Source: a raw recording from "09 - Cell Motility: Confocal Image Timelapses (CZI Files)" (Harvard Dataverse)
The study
Live cells with a constitutive red reporter were imaged hourly in hydrogels (3D culture inferred) under three conditions: Control, Stiff and CondMed (inferred: untreated, gel stiffening, conditioned medium). Each has three gels with three fields per gel, imaged in four sessions. Species, cell type and gel composition are not stated.

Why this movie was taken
It is one of many routine recordings made for tracking cell motility: CondMed, gel 2, field 3, first session. Both panels show the same 639 µm field (1.07 µm/pixel; 10x/0.30 confocal). Left, grey: red reporter, maximum projection of 27 planes (nominal step 5.67 µm), so movement in depth is not shown. Right: the same signal in red over brightfield (middle plane only), used by the authors to track gel drift. 11 frames, 1 h apart, labelled hours 2-12; hour 0, treatment timing and dose are unknown. Contrast is fixed within the movie, gamma 0.65, and the brightest parts saturate. Drift is uncorrected, so motion shared by the whole field is gel or stage drift. Cells can brighten or fade by changing depth. Brightfield also shows objects outside the imaged depth; large round outlines are unidentified.

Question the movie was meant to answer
Do the cells move or change shape over these 10 hours, apart from gel drift, and how?

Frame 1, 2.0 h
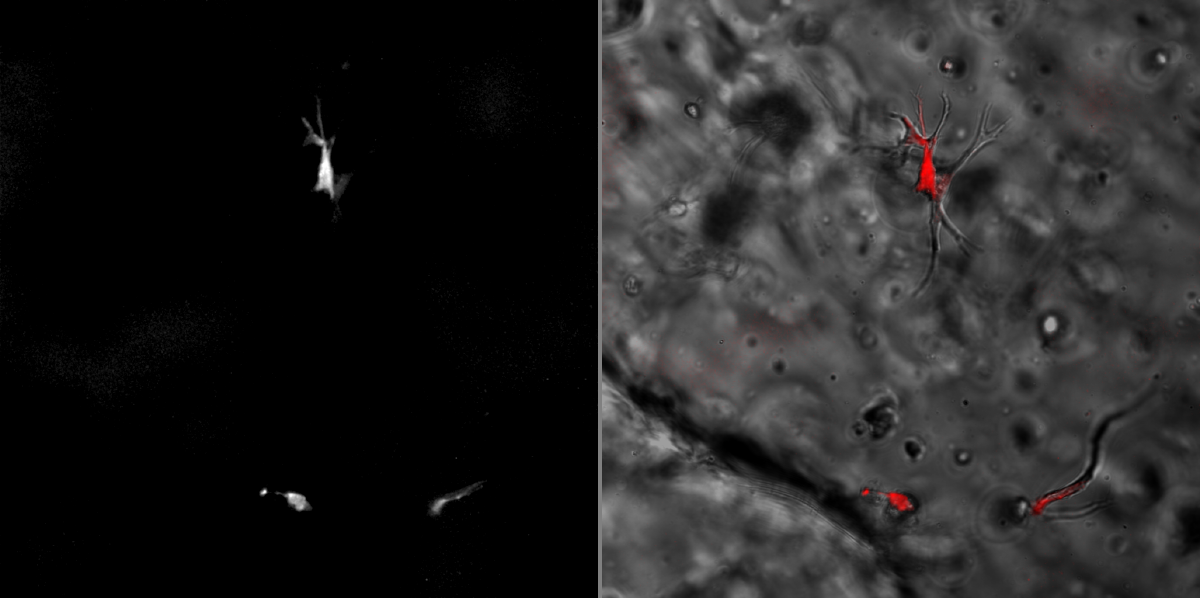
Living cells embedded in a hydrogel here are exploring a three-dimensional matrix that surrounds them on every side. In other 3D gels, spread cells of this kind push out actin-driven protrusions, grip the matrix through integrins, pull with actomyosin, and advance only if the gel yields, is cut by proteases or leaves room to squeeze through. The conditioned medium presumably carries secreted factors that could alter this behaviour; the recording asks whether cells migrate, or only reshape their protrusions in place.

At 2 h, three reporter-positive cells or groups show distinct states. The upper cell is already highly branched: a bright, elongated body bears forked processes at both ends, spanning roughly 200 µm in brightfield. Its reporter fades along these arms, probably because they hold little cytoplasm, although the dimmer lobe beside the body could belong to a second, overlapping cell. Near the lower right, a polarised cell extends one long, curved process from a reporter-rich base, with a thinner branch alongside. Between it and the dark diagonal boundary, a compact cell has a small separate bright spot, perhaps a bleb, fragment or connected protrusion. Such long arms show that spreading began before this frame, but not that any cell is travelling.

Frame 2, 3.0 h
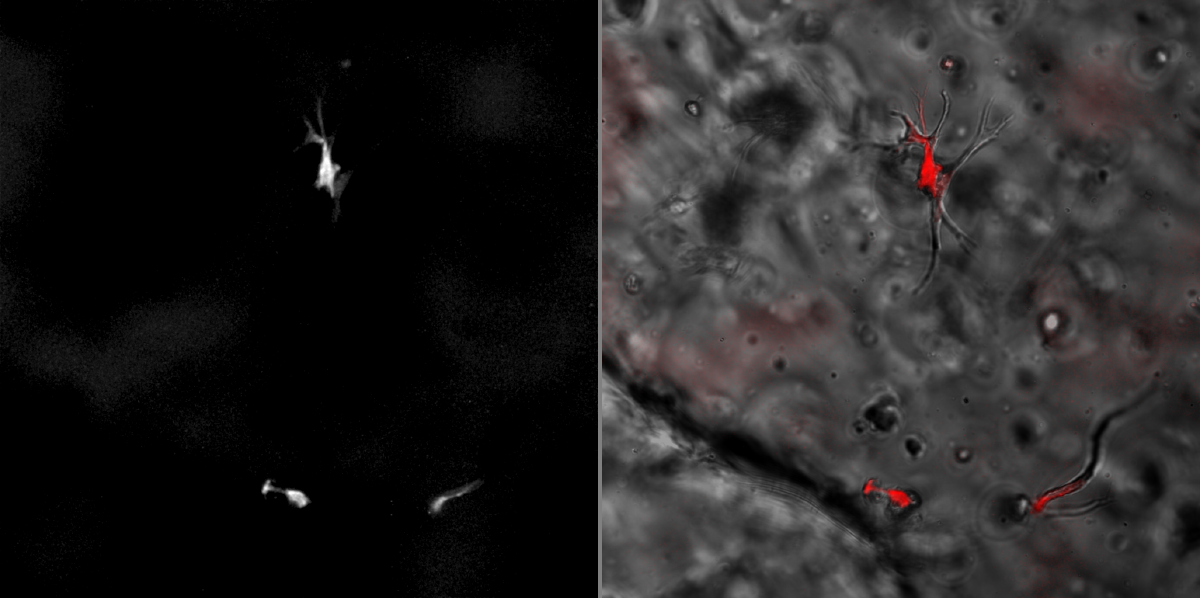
The compact cell near the dark boundary now shows clear connection to its small neighbouring spot: a reporter-filled neck joins the body to a larger, flared end, making a dumbbell about 50 µm long. This supports the spot being part of a protrusion rather than a detached fragment. Cytoplasm probably moved into a thin arm that already existed, widening its tip, as happens when actin-driven protrusions swell where the matrix gives way. The flared end bends along the edge of a rounded clear outline in brightfield, so the arm may be spreading over a pocket or a clear swelling. The body has shifted only a few micrometres, much of it shared with its surroundings, so this is reshaping, not yet migration.

The branched upper cell keeps its arms, but its bright body puts out a bulge roughly 6 µm wide on the side facing the dim lobe, and the reporter in its lower stem about doubles. A cortical bulge and local inflow of cytoplasm would explain both. The long-armed cell keeps its outline while its reporter-rich base brightens. Diffuse haze also rises slightly, as it does in control gels at this hour, so it belongs to the imaging rather than to these cells and may exaggerate faint signals.

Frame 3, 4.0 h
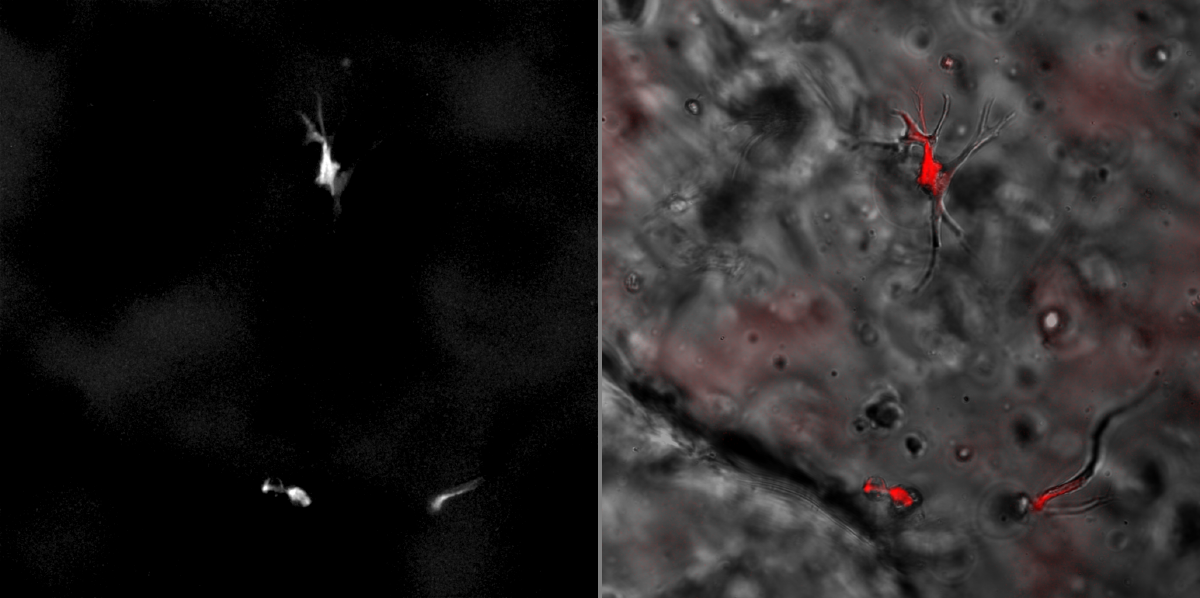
The compact cell is filling and branching the neck of its anchored arm. The neck holds more reporter than an hour ago, and a fine curved side strand now rises from it near the body, following the rounded clear outline beside the tip. A new actin-based sprout, or a membrane fold filling with cytoplasm, probably forms this strand. The body becomes longer, but its distance from the tip stays within about 1 µm and the cell otherwise follows the slight drift of the gel, so the cell is neither advancing nor retreating.

The branched cell begins to shorten two of its arms. In brightfield, the forked end of the slender lower side branch has withdrawn by roughly 20 µm, leaving a faint line ahead of a blunter tip, while the neighbouring main lower arm stays sharp. One upper-fork prong also ends about 5 µm shorter. Loss of adhesion at those tips followed by actomyosin contraction would explain this, though a tilt in depth could too. Reporter in the lower stem and the body's new bulge both persist. The long-armed cell keeps its arms in place while its base continues to brighten. No cell has clearly migrated.

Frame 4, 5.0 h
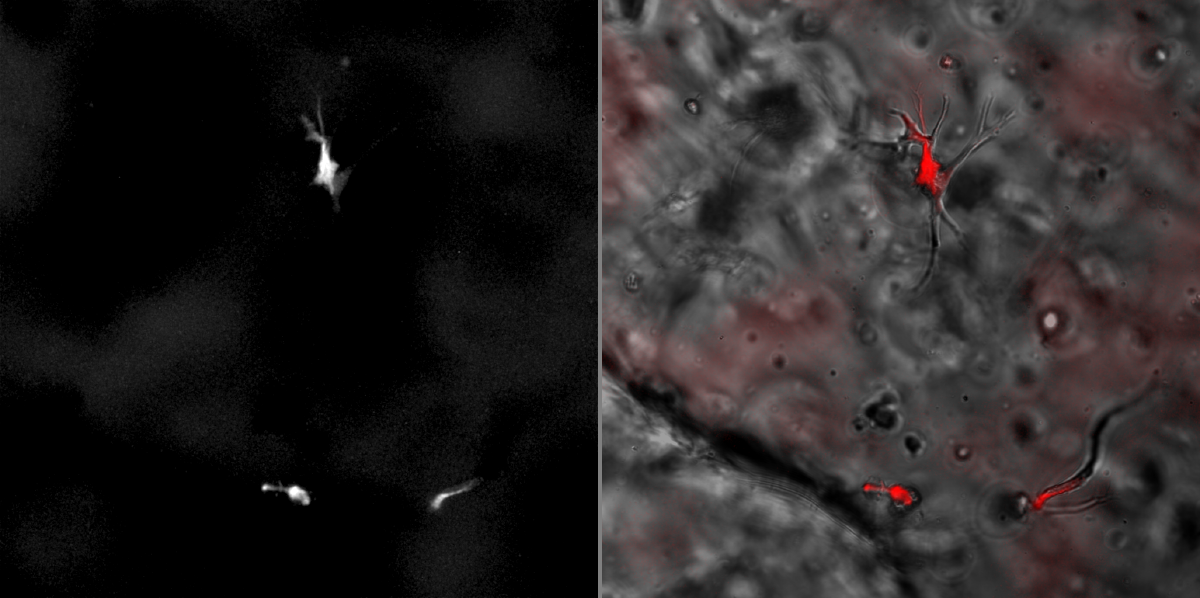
The compact cell is still remodelling its one anchored protrusion without travelling. Its flared end has shrunk to a small knob holding about a third less reporter, while the neck looks straighter and evenly filled and the side strand on it has shortened to a stub. Cytoplasm has probably moved from the tip back into the neck, with cortical tension pulling the arm taut, though tilting in depth could also change the outline. The body stays at the same distance from the tip. Filling and emptying of the same arm over successive hours suggests the cell is probing the matrix without pulling itself forward.

The branched cell holds its main arms and its body bulge in place. The end of its lower side branch fades further beyond the blunt tip, continuing the withdrawal, while the base of that branch remains thick. Reporter at its upper fork looks slightly more gathered toward the body, a change small enough to come from depth. The long-armed cell keeps its arms, and its reporter gathers further toward the base, so a steady outline does not mean a static cytoplasm. With almost no gel drift this hour, the fixed main arms argue for lasting adhesion or confinement by the gel rather than migration.

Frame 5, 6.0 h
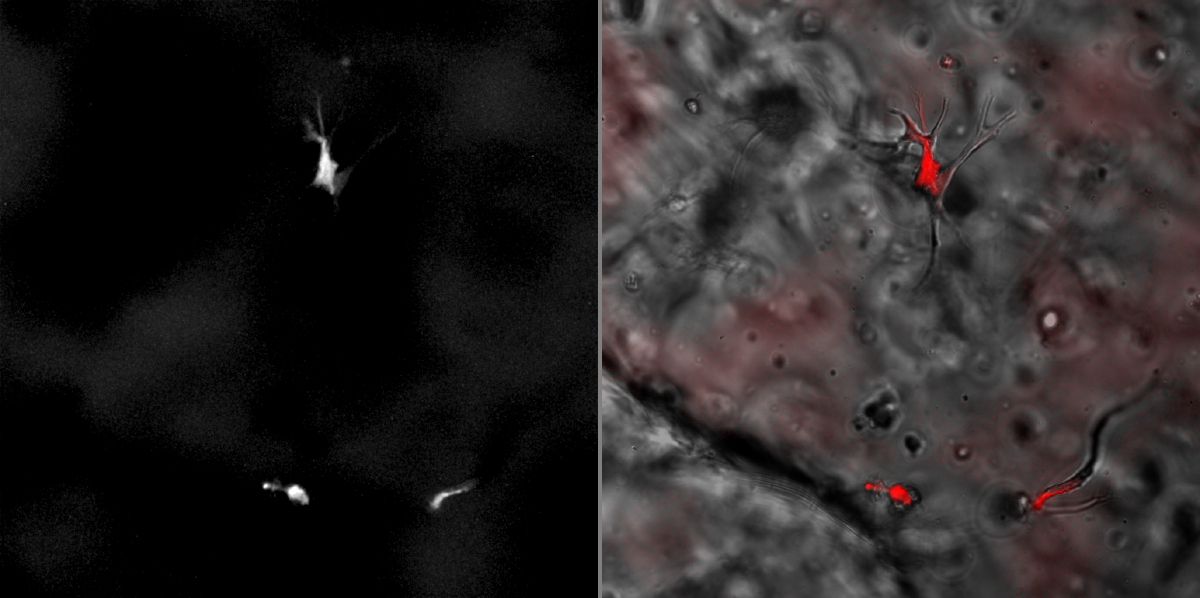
The branched cell loses most of its slender lower side branch. The thick base of that branch, sharp an hour ago, is reduced to a faint line, while the main lower arm beside it and the upper forks stay equally sharp in brightfield. This selective loss favours real retraction, probably as its adhesions failed and actomyosin drew the cytoplasm in; a tilt of that branch out of the brightfield plane is the main alternative. Reporter in the lower stem falls by about half at the same time. A dark, out-of-focus mass beside the cell also contracts and shifts some 15 µm toward the stem; it could be a neighbouring cell outside the imaged depth, but its identity is unknown.

Reporter becomes easier to follow along the upper-right arm and into one upper-fork prong, even though that prong narrows and shortens in brightfield. Cytoplasm may be redistributing between arms. The dim lobe remains much dimmer than the body, so a second, overlapping cell is still possible.

The compact cell's knob stays small, and its neck is more diffuse but no less filled, again without body travel. The long-armed cell holds its outline.

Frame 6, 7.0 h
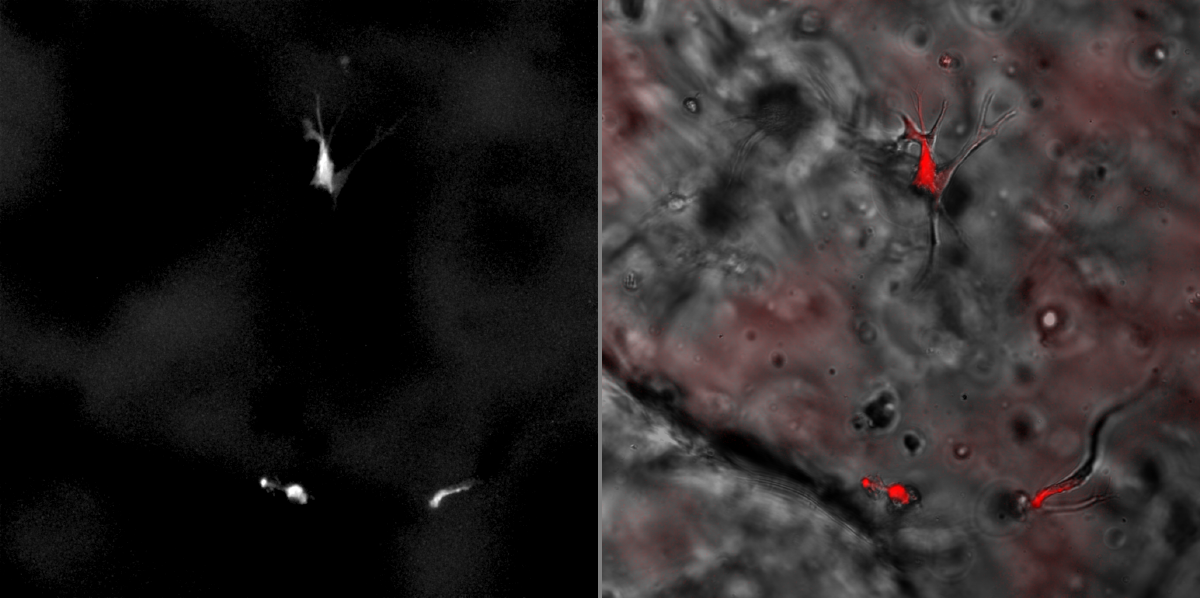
The branched cell is reshaping its body while its main arms stay in place. The bulge on the body's side smooths away by roughly 5 µm, leaving a more evenly tapered, triangular outline, and reporter fills a little more of the upper-left fork. Cortical actomyosin may be tightening that side and pushing cytoplasm elsewhere, though a small turn or depth change could look similar. Reporter can be followed along the upper-right arm out past its split, so the fuller signal seen last hour was not a passing flicker, although haze is still rising too. Only a thin thread remains where the lower side branch stood. This fits a fine fibre left along the path of a retracted arm, and the main lower arm next to it is unchanged.

The compact cell's knob refills and rounds up while its neck empties somewhat and stays uneven. Cytoplasm has probably returned to the tip, another reversal within the same anchored arm rather than a step forward. The long-armed cell holds its shape, with more reporter at its base. Only slight shared drift is evident, so none of the three cells has clearly migrated.

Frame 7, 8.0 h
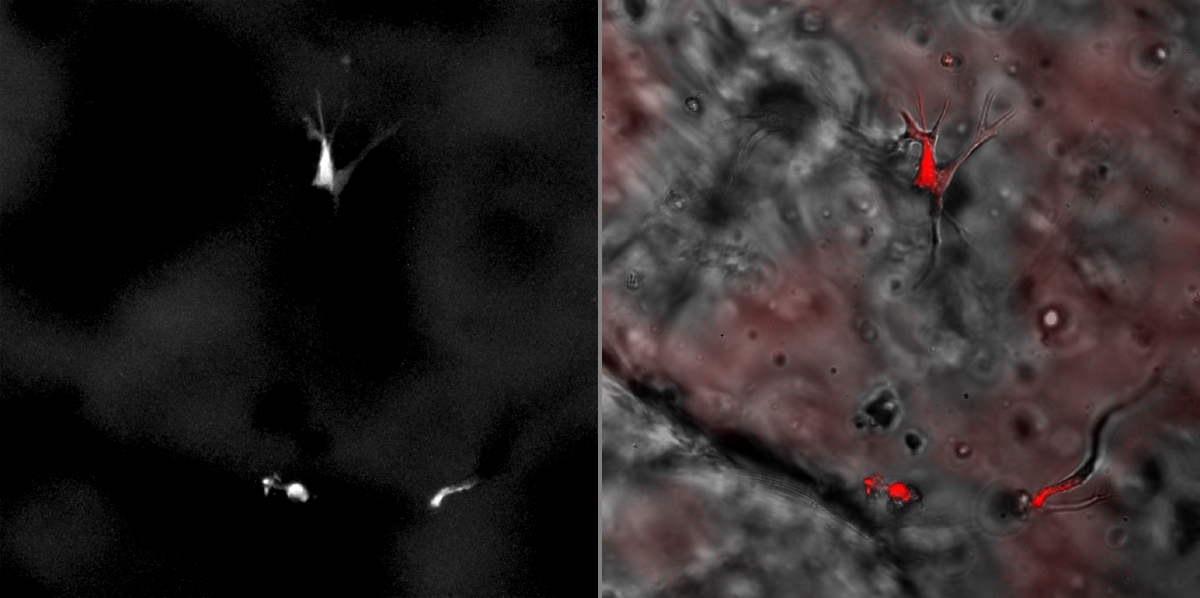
The compact cell adds a short prong to the tip of its arm. The bright knob remains, and a reporter-filled finger about 10 µm long now drops from it toward the dark boundary, while a separate strand curves above the neck along the rounded clear outline. A new actin-driven protrusion probably emerged from the anchored tip, as cells do when testing several paths through a matrix. A turn of the tip could also reveal an existing branch, so whether the prong persists will matter. The body has moved no more than the slight shared drift, so this is a change of form within the same arm, not travel.

The branched cell appears to carry more reporter through its dim lobe and upper-right arm. Haze jumps this hour, as it does in control gels, so much of this apparent gain may come from imaging rather than inflow of cytoplasm. One upper-fork prong continues to thin and shorten in brightfield, although its reporter reaches farther along it. Fine threads are sharper along the line of the retracted lower side branch, without the thick arm returning. The long-armed cell keeps its outline with a brighter base, and no cell has migrated.

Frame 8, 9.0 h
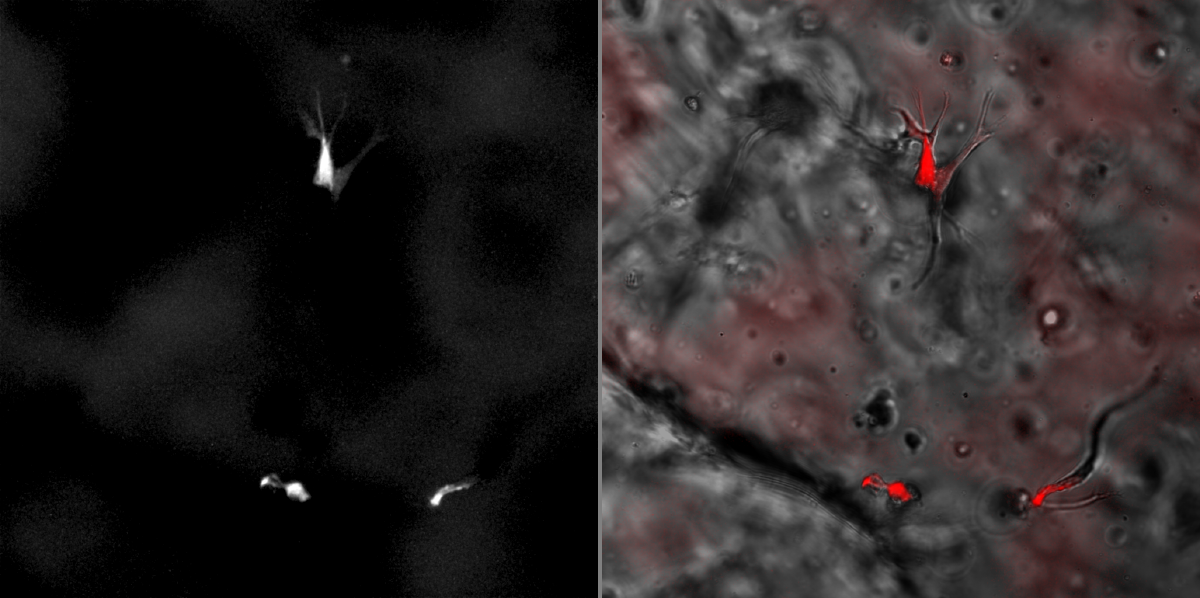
The branched cell pulls back the outer prong of its upper-right arm. The prong reached well past the split at 8 h and is now a short stub, about 30 µm shorter in both reporter and brightfield, with only a faint thread along its old path. The neighbouring prong and the arm shaft keep their sharpness, so a focus shift is unlikely to explain it. The tip probably lost adhesion and actomyosin drew it back; in other cells, a rise in active RhoA precedes such retractions [PMC8942371]. The arm's shaft remains well filled, so the loss is confined to one branch. The body and main arms hold their places, so this is pruning, not travel.

The compact cell's short prong has gone after one hour, and its tip is again a single flared end. The strand above the neck now meets the tip, so neck and strand enclose a small clear gap in a loop. This fits an arm spreading around the rounded outline beside it while the tip stays put. The long-armed cell is little changed, and no cell has migrated.

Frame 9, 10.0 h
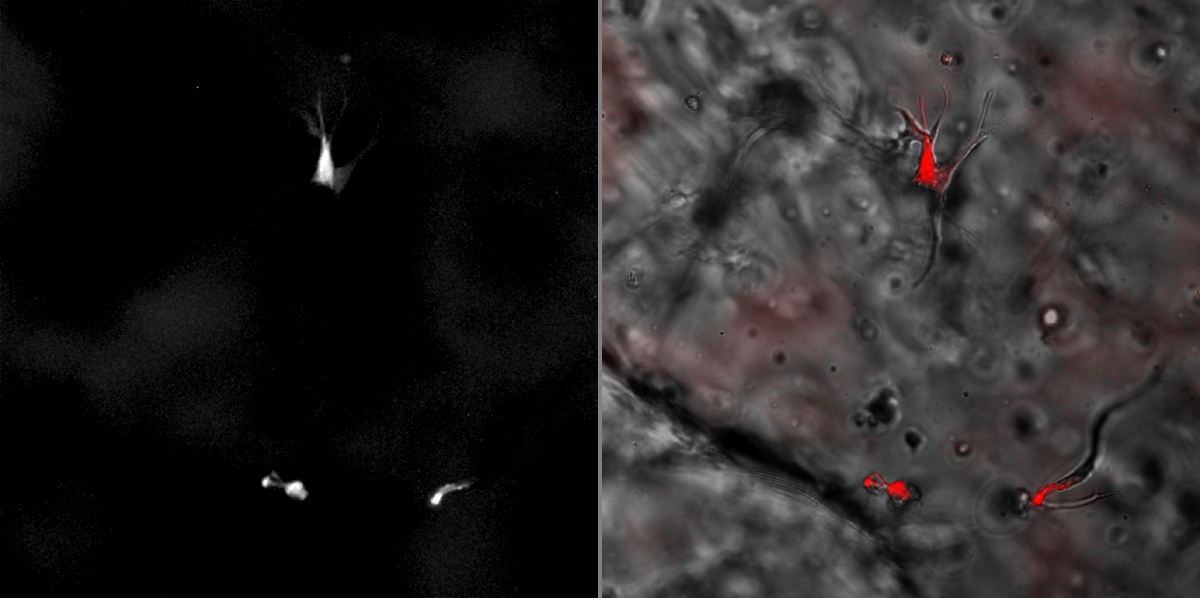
The branched cell extends one prong of its upper fork while its pruned branch stays short. The prong appears roughly 10 µm longer in both views, even though haze has fallen, which would hide rather than create a faint tip; new actin assembly probably drives it. The other, upper-left prong loses reporter at the same time, so cytoplasm may be shifting between them. The stub of the pruned prong has receded a few micrometres more, with only a faint thread ahead of it, so the retraction has held for a second hour.

Reporter in the dim lobe and upper-right arm has faded. Haze drops sharply at this hour in control gels too, so this fading is mostly not evidence of draining. The lower stem has also lost nearly all its reporter, a larger fall than in the lobe above it, and cytoplasm may have withdrawn there.

The compact cell has gathered its flared end into a rounder knob, still joined to the body by a looped, double-stranded neck, and its body does not travel. Tip cytoplasm probably rounded up under cortical tension, another reversal within the same anchored arm. The long-armed cell keeps its arms and its bright base.

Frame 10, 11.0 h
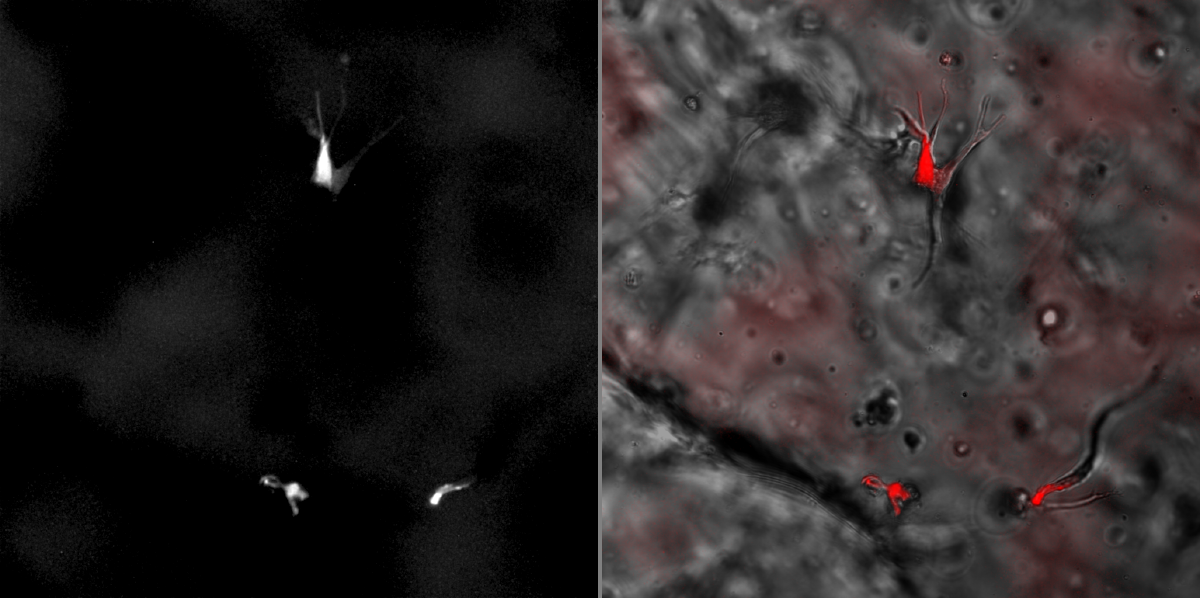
The compact cell has broken its pattern of working one arm. A new short protrusion, roughly 15-20 µm long, leaves the side of the body away from the branched cell, and the rounded body becomes angular around it. Local actin assembly or a pressure-driven bulge probably opened this second direction, with body cytoplasm filling it. A turn of the cell could contribute, but no comparable process was visible there before. The older arm also changes: its knob shrinks and a curved strand extends past it like a hook, yet the arm's end stays put, so the cell has gained a direction without travelling.

The branched cell has regrown the outer prong of its upper-right arm. The prong is thick again in brightfield and refills with reporter along the path still marked by a faint thread, advancing 20-30 µm within the hour. The neighbouring prong stayed sharp throughout the loss and return, so a true cycle of retraction and extension is more likely than a change of depth. Regrowth along the old path suggests that the thread, or a channel in the gel, guided it. The longer upper-fork prong persists and gains slightly. The long-armed cell remains in place.

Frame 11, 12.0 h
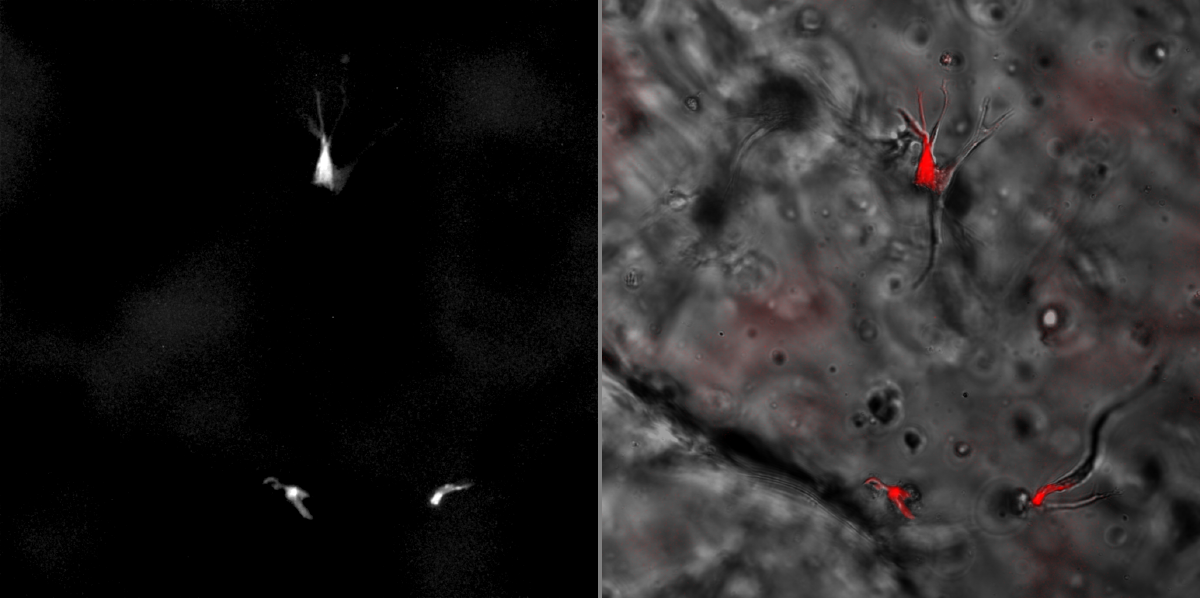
The compact cell is strengthening its second direction. The protrusion that appeared last hour is now broader and about 10 µm longer, and its tip has swung roughly 15 µm toward the long-armed cell's side. The older arm empties: its bright terminal knob, present in every earlier frame, is gone, leaving a slender, dim hook. Cytoplasm has probably shifted into the new arm, where actin assembly or pressure drives growth, making the cell more spindle-shaped. Rotation could alter these outlines, but persistence for a second hour supports a real protrusion. The end of the hook lies within a few micrometres of the old tip and the body has moved only a few micrometres, so the cell is repolarising at most, not yet migrating.

The branched cell keeps its arms. Reporter looks fainter along its upper-right arm because haze falls again, as it does in control gels, yet both prongs remain in brightfield, so the regrown one has persisted. The longer upper-fork prong persists too, while its upper-left neighbour has lost most of its reporter. The long-armed cell keeps its outline. Over these 10 hours, the cells reshape and retract or regrow branches around anchored bodies without clear net migration; whether conditioned medium influences this cannot be judged from one field.

